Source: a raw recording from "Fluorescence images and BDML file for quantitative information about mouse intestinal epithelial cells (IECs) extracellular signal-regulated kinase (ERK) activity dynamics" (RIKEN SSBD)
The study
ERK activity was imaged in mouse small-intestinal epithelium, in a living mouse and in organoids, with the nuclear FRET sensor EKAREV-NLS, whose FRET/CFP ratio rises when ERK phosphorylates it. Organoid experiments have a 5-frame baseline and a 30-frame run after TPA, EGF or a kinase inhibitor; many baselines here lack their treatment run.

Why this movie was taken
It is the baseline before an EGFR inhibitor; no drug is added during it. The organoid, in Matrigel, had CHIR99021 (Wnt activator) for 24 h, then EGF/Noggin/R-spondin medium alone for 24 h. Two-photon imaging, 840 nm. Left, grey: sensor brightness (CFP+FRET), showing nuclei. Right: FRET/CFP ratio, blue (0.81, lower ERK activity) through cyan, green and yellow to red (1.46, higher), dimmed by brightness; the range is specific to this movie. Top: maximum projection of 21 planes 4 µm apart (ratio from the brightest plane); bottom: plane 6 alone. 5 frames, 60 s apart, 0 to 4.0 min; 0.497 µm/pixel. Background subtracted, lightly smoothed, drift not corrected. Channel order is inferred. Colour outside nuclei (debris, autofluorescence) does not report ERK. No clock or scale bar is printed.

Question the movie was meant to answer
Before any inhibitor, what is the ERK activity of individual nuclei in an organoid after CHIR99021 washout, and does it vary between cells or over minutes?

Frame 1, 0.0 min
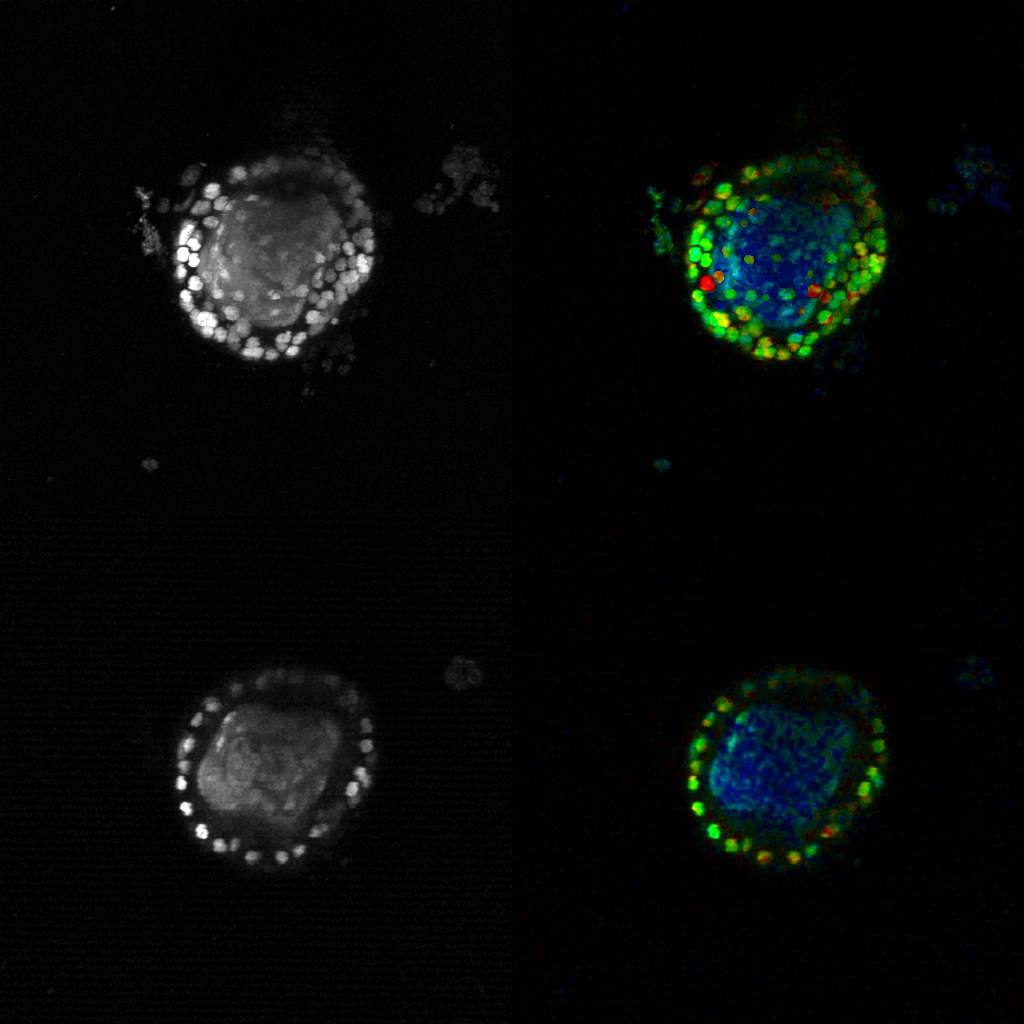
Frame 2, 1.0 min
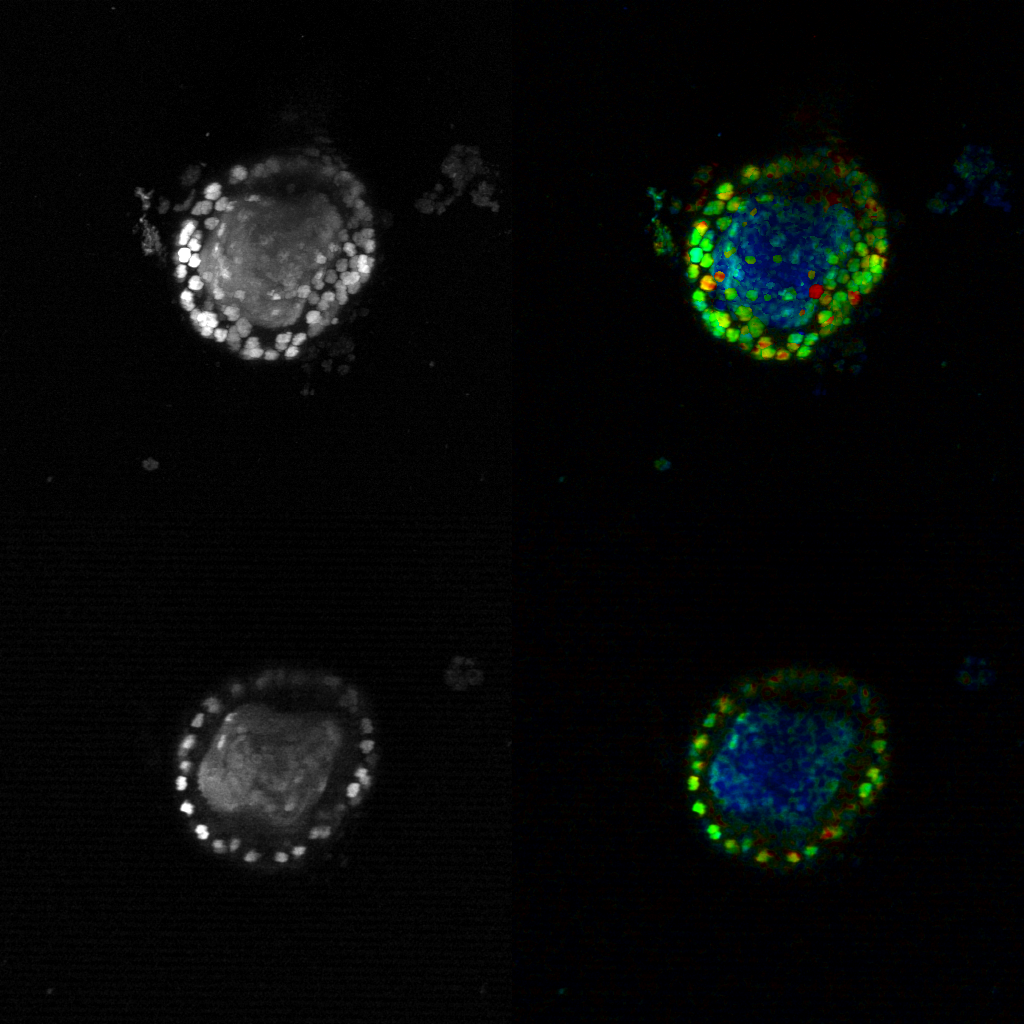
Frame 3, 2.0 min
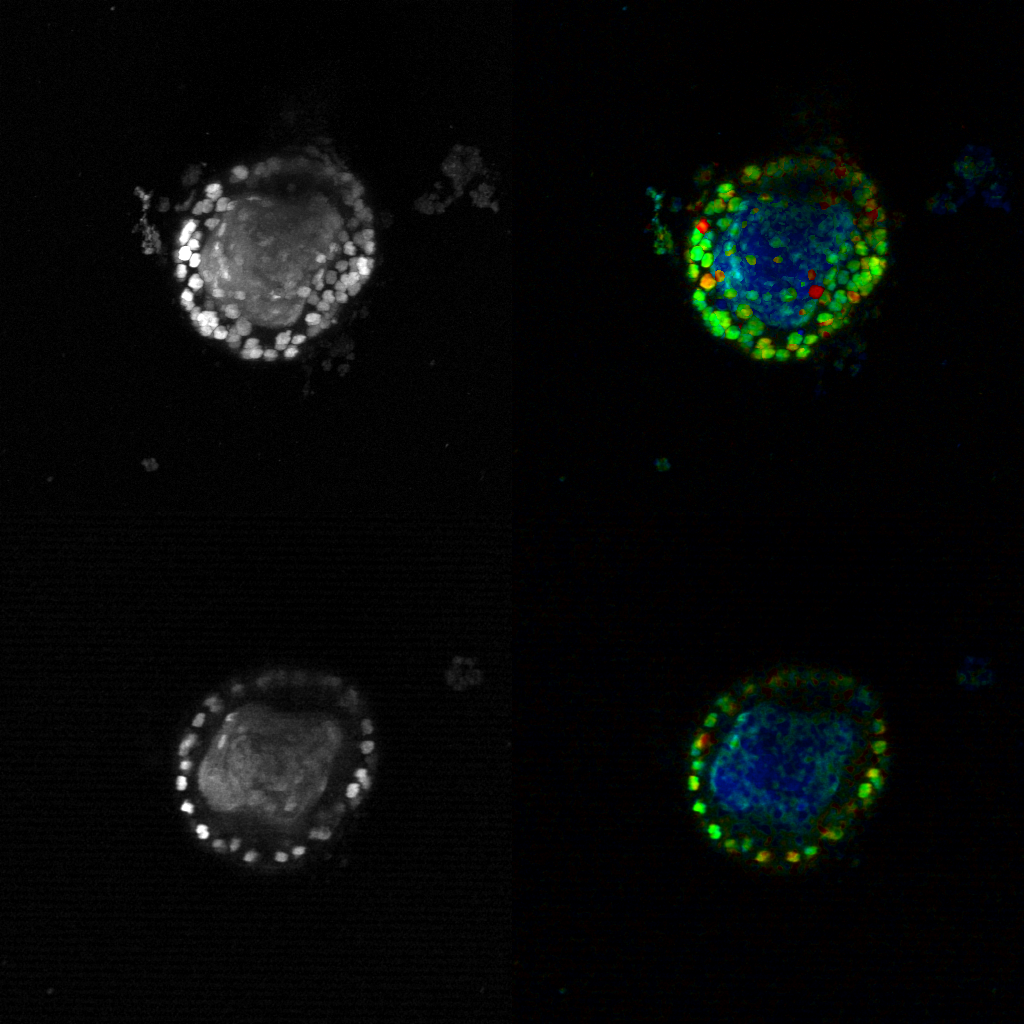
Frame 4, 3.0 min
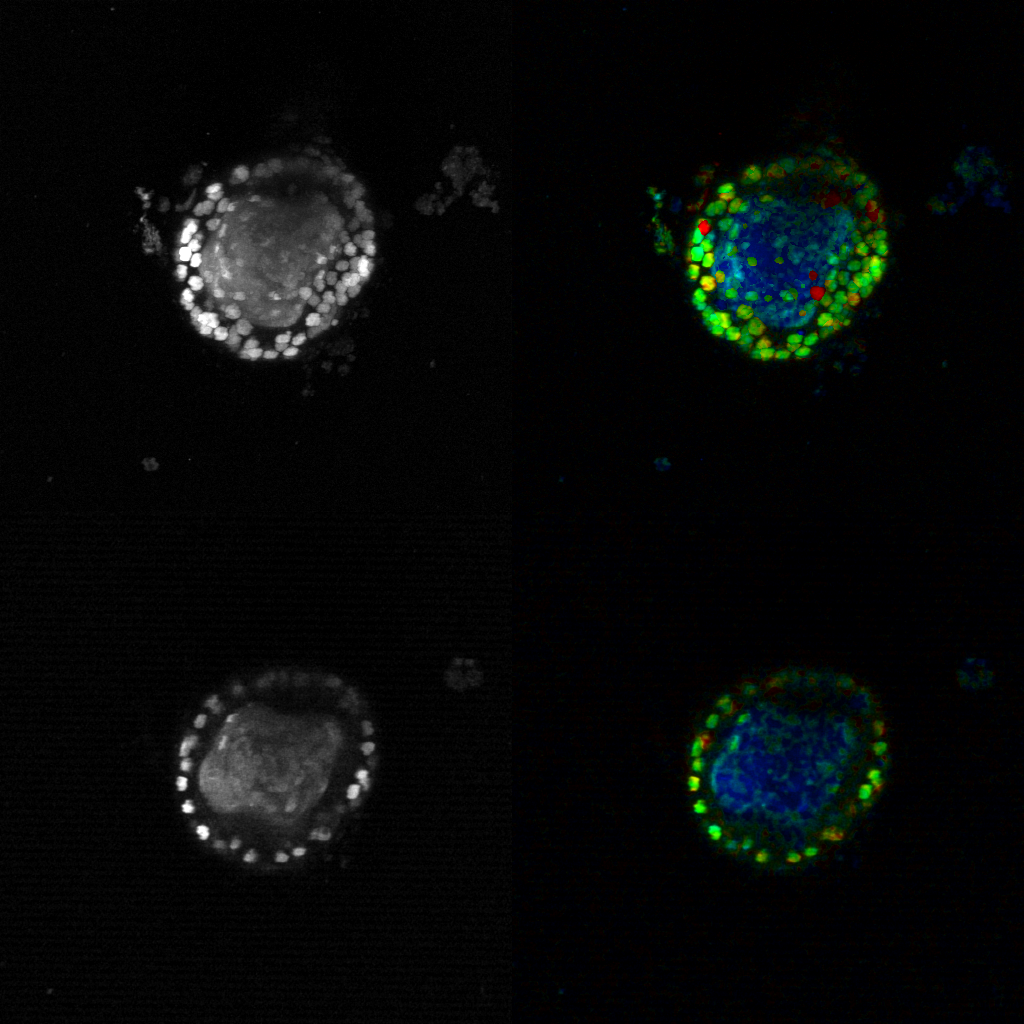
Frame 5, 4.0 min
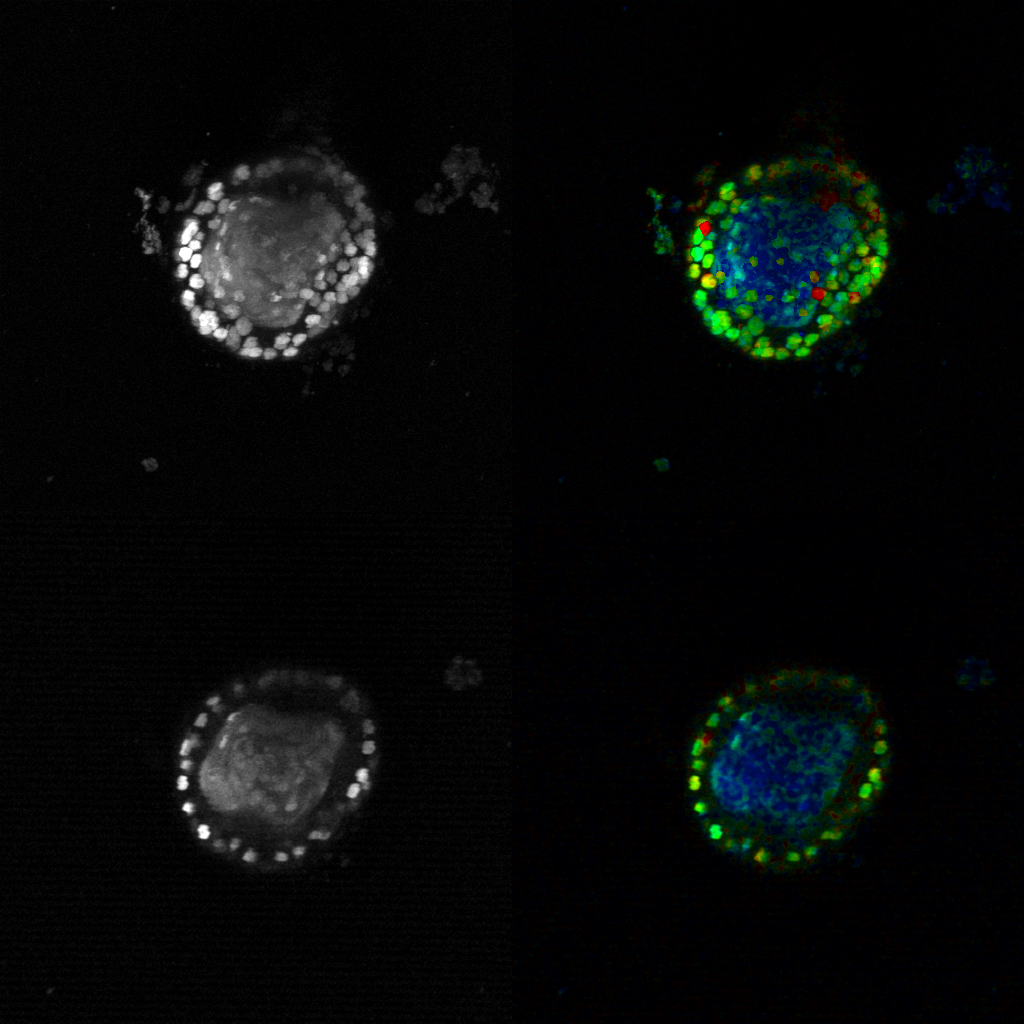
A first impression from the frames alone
A single cell switches to near-maximal ERK activity within about two minutes and holds it, with no drug added. The frames show one nucleus going from a moderate ratio (about 1.18 in the notes) at 0 min, through a partly high state at 1 min, to about 1.43 at 2 min, then staying near the top through 4 min. Adjacent nuclei do not follow. EKAREV-NLS ratio is known to rise when ERK phosphorylates it, so this is most simply a spontaneous ERK activation. The step is several times the usual frame-to-frame scatter. The cause is a guess: very local ligand release, cell-intrinsic pathway firing, or a state such as stress, extrusion or entry into division. A high nucleus moving into the brightest plane could imitate part of it.

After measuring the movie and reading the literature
One gut cell's ERK signal climbs within minutes
With no drug added, 1 of 42 measured nuclei in a mouse gut organoid climbs from an ordinary to a very high ERK sensor signal in two to three minutes, most likely the start of a spontaneous pulse already described in these organoids, although a depth change cannot be fully excluded.

The film asks whether ERK activity differs between cells, or over minutes, in an organoid recovering from Wnt activation. The test that would settle this finding cannot be run: CFP and FRET moving in opposite directions through all 21 planes. Brightness is clipped and the raw channels are missing.

What is seen is one event: 1 of 42 nuclei passes the rise criterion. Its sensor ratio goes from 1.19 through 1.31 and 1.42 to the display ceiling of 1.46, and two automatic projection measurements agree. The three nearest measured nuclei are flat. One-minute scatter is 0.034-0.047, so noise, bleaching and colour scaling do not explain it. The final level is a lower bound, and 'holds' is only partly measured.

Could the projection have produced it? Partly, perhaps. The nucleus is changing depth: in plane 6 it fades from 0.54 to 0.34 while its neighbour brightens. Three other plane-6 nuclei that change brightness strongly swing 0.17-0.23 in ratio, and the automatic plane-6 seed nearest this cell, lying towards the neighbour, shows no net rise. Against this, a disc on the cell in plane 6 goes 1.14, 1.26, 1.40. No high patch is visible there in frame 1, and none of the other 29 plane-6 detections rises by 0.2 net. The red patch barely moves sideways. A hidden nucleus would have to replace the visible one almost completely within two minutes. I weigh this rival at about 19%.

The event is not special to this organoid. Comparable rises occur in 1 of 34 and 2 of 19 nuclei in two untreated baselines (the second noisier), and in about two nuclei of 31 detections in a probable baseline. In the last, a large nucleus goes up and down without changing outline. Falls are about as frequent. The starved movie gives 2 of 29 hits while focus shifts and 0 of 32 in frames 11-15, so it is no clean negative.

The nearest paper, and likely source, PMC5988836, describes spontaneous, irregular pulses in most cells of ordinary-medium organoids, without spread to neighbours. They depend on EGFR, and CHIR99021 makes them more frequent. In mouse embryonic stem cells the same sensor shows pulses about 10 min wide, so four minutes would show only part of one (inference).

My conclusion: the observation is real, and most probably (about 75%) the rising phase of a known kind of pulse. Its cause is untested: ligand, stress and division are guesses. What remains new is one such rise in one CHIR-washout organoid, a condition reported in the passages I read only for inhibitor response (Fig. 6d).

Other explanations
1) A second, already-high nucleus at another depth takes over the brightest plane, or mixing with the touching neighbour changes: about 19%. For: the two nuclei exchange brightness in plane 6, and frame 2 has a within-nucleus gradient; three other plane-6 nuclei changing brightness >1.4-fold swing 0.17-0.23; the automatic seed towards the neighbour is flat. A two-component fit in plane 6 can describe the data, but needs the moderate component to fall from 0.253 to 0.034-0.077 by frame 3 while a high one rises from 0 to 0.10-0.14. Against: that requires a near-complete swap in two minutes with little sideways movement, no high patch is visible in plane 6 beforehand, and none of the other changing nuclei rises net. Not excluded without all planes.

2) Mitosis, apoptosis or extrusion altering the sensor: about 4%. For: small shift in depth. Against: the nucleus stays compact and bright. PMC10257726 excluded proliferating cells because both channels drop; no drop in the projection, though it is clipped. No marker, so untested.

3) Noise, bleaching, drift or display scaling: about 2%. Against: 6-8 single-step SDs, neighbours flat.

4) Local ligand as the cause of a pulse: untested. The three nearest nuclei do not respond, and the paper saw no propagation in ENR.

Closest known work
Nearest: PMC5988836 (opened). Same: sensor, mouse intestinal organoids, spontaneous non-propagating single-cell pulses in ENR. Differs: 1.5-min sampling over 90 min, 6-min smoothing for pulse fitting. Left as new: only that one such rise is seen in one CHIR-washout organoid, for which I found no pulse data in the passages read.

PMC10257726 (opened). Same sensor, spontaneous pulses about 10 min wide. Differs: mouse ES cells, 3-min sampling.

PMC4337632 (opened). Nuclear ERK FRET sensor in mouse skin, 90-s sampling. Differs: activation spreads between cells, linked to G2/M.

PMC9499537 (opened). Human colon organoid monolayers, ERK waves around apoptotic cells. Differs: translocation reporter, multi-cell waves.

PMC7395546, PMC6220176 and PMC8918804 (not opened; titles and abstracts only). ERK pulses in other cell types.

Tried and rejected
- Separate CFP and FRET traces from brightness and hue: computed but not usable. The projection is clipped, and focus lowers both channels in plane 6.
- Does focus change alone mimic it? Among 30 plane-6 detections, 3 others change brightness >1.4-fold; they swing 0.17-0.23 in ratio, none rises net, and none of the other 29 has a net rise of 0.2 or more. Focus is weakened as an explanation, not excluded.
- Hidden high nucleus in frame 1: none visible in plane 6; 8 pixels slightly above 1.3 in the projection.
- A bright faller at (282,193), 1.46 to 1.28 at constant brightness: possibly a falling phase, or an optical effect; not resolved. My earlier hand-placed disc missed its centre.
- Spread to neighbours: nearest three flat.
- The starved/EGFR-inhibited movie as a negative control: rejected, focus shifts.
- Literature on CDK1 cross-talk of this sensor in mitosis: no direct paper found.

